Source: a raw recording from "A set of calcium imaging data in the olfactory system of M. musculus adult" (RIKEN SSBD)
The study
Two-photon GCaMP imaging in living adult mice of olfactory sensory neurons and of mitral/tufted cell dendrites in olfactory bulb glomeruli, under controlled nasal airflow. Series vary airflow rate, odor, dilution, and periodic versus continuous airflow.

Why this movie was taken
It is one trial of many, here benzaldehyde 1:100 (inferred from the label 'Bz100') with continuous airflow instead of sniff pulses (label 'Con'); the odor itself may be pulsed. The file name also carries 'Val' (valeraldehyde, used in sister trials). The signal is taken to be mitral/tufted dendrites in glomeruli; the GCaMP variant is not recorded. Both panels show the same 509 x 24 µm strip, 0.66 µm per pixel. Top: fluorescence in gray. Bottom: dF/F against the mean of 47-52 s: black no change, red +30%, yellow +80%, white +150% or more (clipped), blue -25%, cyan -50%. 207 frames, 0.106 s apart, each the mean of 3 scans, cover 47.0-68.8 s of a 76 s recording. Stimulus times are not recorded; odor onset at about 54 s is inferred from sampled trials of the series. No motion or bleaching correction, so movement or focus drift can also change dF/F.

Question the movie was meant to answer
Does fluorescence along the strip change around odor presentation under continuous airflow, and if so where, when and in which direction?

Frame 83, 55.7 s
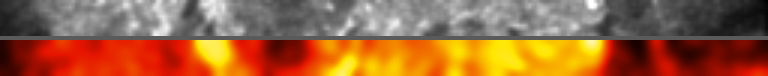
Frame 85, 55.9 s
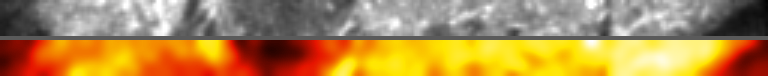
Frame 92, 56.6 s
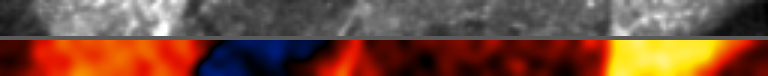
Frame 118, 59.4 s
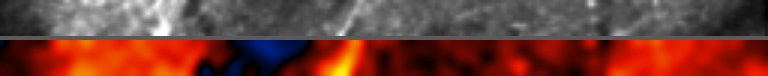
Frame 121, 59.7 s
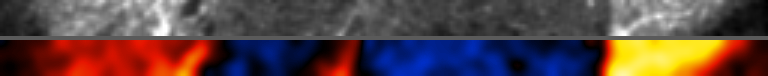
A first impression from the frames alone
Neighbouring glomeruli alternate at the same 0.6 s beat. Seen: from the first beat, far-glomerulus calcium lags mid-strip by about 0.2-0.27 s. The two then nearly alternate across a sharp border at 59.7/60.0, 60.3/60.5 and 61.2/61.5 s. From the notes: in sister valeraldehyde trials of a similar strip the two peak together, so the lag probably depends on odor and glomerulus. Established: mitral and tufted responses can lock to different sniff phases. Inference: odor identity may be carried in relative phase between adjacent glomeruli, even without imposed sniffs. The source could be receptor kinetics in the nose, a tufted versus mitral difference, or short-axon/periglomerular inhibition. With one benzaldehyde trial, this is not yet shown to be reproducible.

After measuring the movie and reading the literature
Two neighbouring smell units beat nearly in alternation
In one benzaldehyde trial two adjoining patches of a mouse's olfactory bulb brighten at the same 0.6-second beat but about a quarter of a second apart, whereas in two valeraldehyde trials of closely matching strips they brighten almost together.

The tests that would settle this cannot be run here: there is one benzaldehyde trial, one dilution and no stimulus record. What follows concerns one pair of patches in three trials.

During benzaldehyde under continuous airflow, two adjoining patches of the mouse olfactory bulb brighten at the same 0.6 s beat but at different moments. The right-hand patch is late in 10 of 10 beats, by 0.237 +/- 0.027 s at the peak and 0.216 s at half-rise; Fourier phase gives 0.26 s, about 158 degrees. The traces are anticorrelated (r = -0.89). Timing is uniform inside each patch and steps at a border of about 11 um. Sideways motion, repeated frames, saturation, frame averaging and scan timing do not account for it. The first reader's observation is confirmed.

In both valeraldehyde trials, of closely matching strips, the same patch is slightly early in 20 of 20 beats, by 0.04-0.05 s. So it is not intrinsically slow. Odor is confounded with trial, however, and the baselines match imperfectly (r = 0.83-0.85).

The simplest account is latency. The first beat is already late, before an earlier beat could shape it, and the far patch has its last peak after its neighbour's last. A delay near half a cycle looks like alternation. Sensory input to glomeruli is known to differ in timing by glomerulus and odor (PMC8059884), although the lag here is at or beyond published spreads. Against a fixed latency, the lag widens from 0.185 to 0.287 s over the train, so adaptation or inhibition probably adds to it. Weak drive is a rival: the patch responds less to benzaldehyde on average. But its first benzaldehyde beat is nearly as large as with valeraldehyde (2.78 vs 3.06-3.39) and still late. Only dilutions would decide.

'Even without imposed sniffs' needs care. Ten beats near 0.60 s in 3 of 3 trials, confined to the odor period, point to pulsed odor delivery; the record allows this but does not state it. Phase is probably relative to an imposed odor rhythm. A mitral-versus-tufted account is weak, because patch order changes with odor. Inhibition between glomeruli remains untested.

A narrow band near the left patch also runs late with benzaldehyde only, though its first rise does not.

The probable source, Iwata et al. 2017, whose title names phase coding of odor identity, could not be read; the label Fig8-S8 Bz-Val suggests it plots this comparison. I rate this a clear example of a known kind of phenomenon.

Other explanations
1. Response strength rather than odor identity. For: average far drive is weaker with benzaldehyde (beat amplitude 0.61 vs 0.99-1.16). Against: the first benzaldehyde beat in the far patch rises 2.78 dF/F, near the valeraldehyde first beats (3.06, 3.39), yet is 0.185 s late; within the trial lag does not follow rise size (Spearman 0.24, p = 0.51, n = 10 beats). Not excluded without dilutions. About 0.2, and may overlap with latency.

2. Inhibition from early glomeruli, or a response on release. For: near-alternation, lag growing over beats, mid-strip below baseline after odor (-0.37). Against: first beat already late, no significant dip before it. About 0.25.

3. Mitral versus tufted dendrites. For: the two types are known to differ in timing. Against: uniform timing within each patch, and order changes with odor. About 0.08.

4. Slow sorption or clearance of benzaldehyde in the nose. For: far patch stays raised after odor (+0.18). Against: mid and left are prompt, so it must be region- or receptor-specific. A form of the latency account.

5. Motion, averaging, scan timing or display. Largely excluded. About 0.03.

6. Trial drift or animal state rather than odor. For: trials 56 versus 60/61, with slightly different baselines. Against: nothing measured can exclude it with one benzaldehyde trial. About 0.15.

On the beat: ten beats in 3 of 3 trials, mid-strip interval 0.600-0.605 s, confined to the odor period, favour pulsed odor delivery, which the record allows. So 'even without imposed sniffs' does not mean an internal rhythm. Breathing is not excluded: pre-odor spectral ratios in that band are 1.1-4.0.

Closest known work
Nearest opened: PMC8059884 (passages), two-photon glutamate imaging on M/T dendrites. Same: lags between glomeruli seen in single trials, consistent across inhalations, specific to glomerulus and odor. Differs: glutamate rather than calcium; inhalation-driven; same-odor spread within a field in awake mice only about 27 ms (median range). Left as new: a delay of 0.22-0.26 s, near half a cycle, under continuous airflow, in one trial.

PMC6397951 (opened): onset latency of juxtaglomerular cells set by glomerulus, spread about 150 ms. Differs: interneurons, single-breath stimuli.

PMC6597857 (opened): M/T latency and duration diversity beyond sensory input, under artificial inhalation. Differs: single inhalations.

PMC9145232 (opened): M/T cells follow pulsed odor at 2 and 20 Hz. Differs: electrophysiology; no phase between neighbouring glomeruli in the passages read. It reports that the strength of coupling is largely odor-independent; that concerns strength, not phase.

PMC8127944 (opened): glomeruli track odor plumes, mean lag 130 +/- 100 ms.

PMC6768483 (opened): odor-dependent glomerular timing not explained by amplitude. Differs: lateral and dorsal bulb sensory responses.

PMC7378796 (opened): sniff-locked phase of sensory axons and M/T cells; cites Iwata 2017.

Iwata et al. 2017: not opened, probable source.

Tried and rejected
- Early inhibitory dip in the far patch at 55.6 s: within noise.
- Lateral motion: shift within 1 display pixel in main.
- Phase gradient or travelling wave: lag is flat inside each patch and steps at the border.
- Fixed scan-timing or position effect: same columns are not late in the two valeraldehyde movies.
- Lag set beat by beat by response size: no relation found (Spearman 0.24, p = 0.51, ten beats), a weak test with so few beats.
- Constant lag: rejected; it grows with beat number in main (0.89, p = 0.001), not in the others (p = 0.53, 0.60).
- A clear pre-odor 0.6 s rhythm: ratios only 1.1-4.0 times the median, so a weak one is not excluded.
- Left patch lags in valeraldehyde: beating too weak (0.04-0.05), not used.

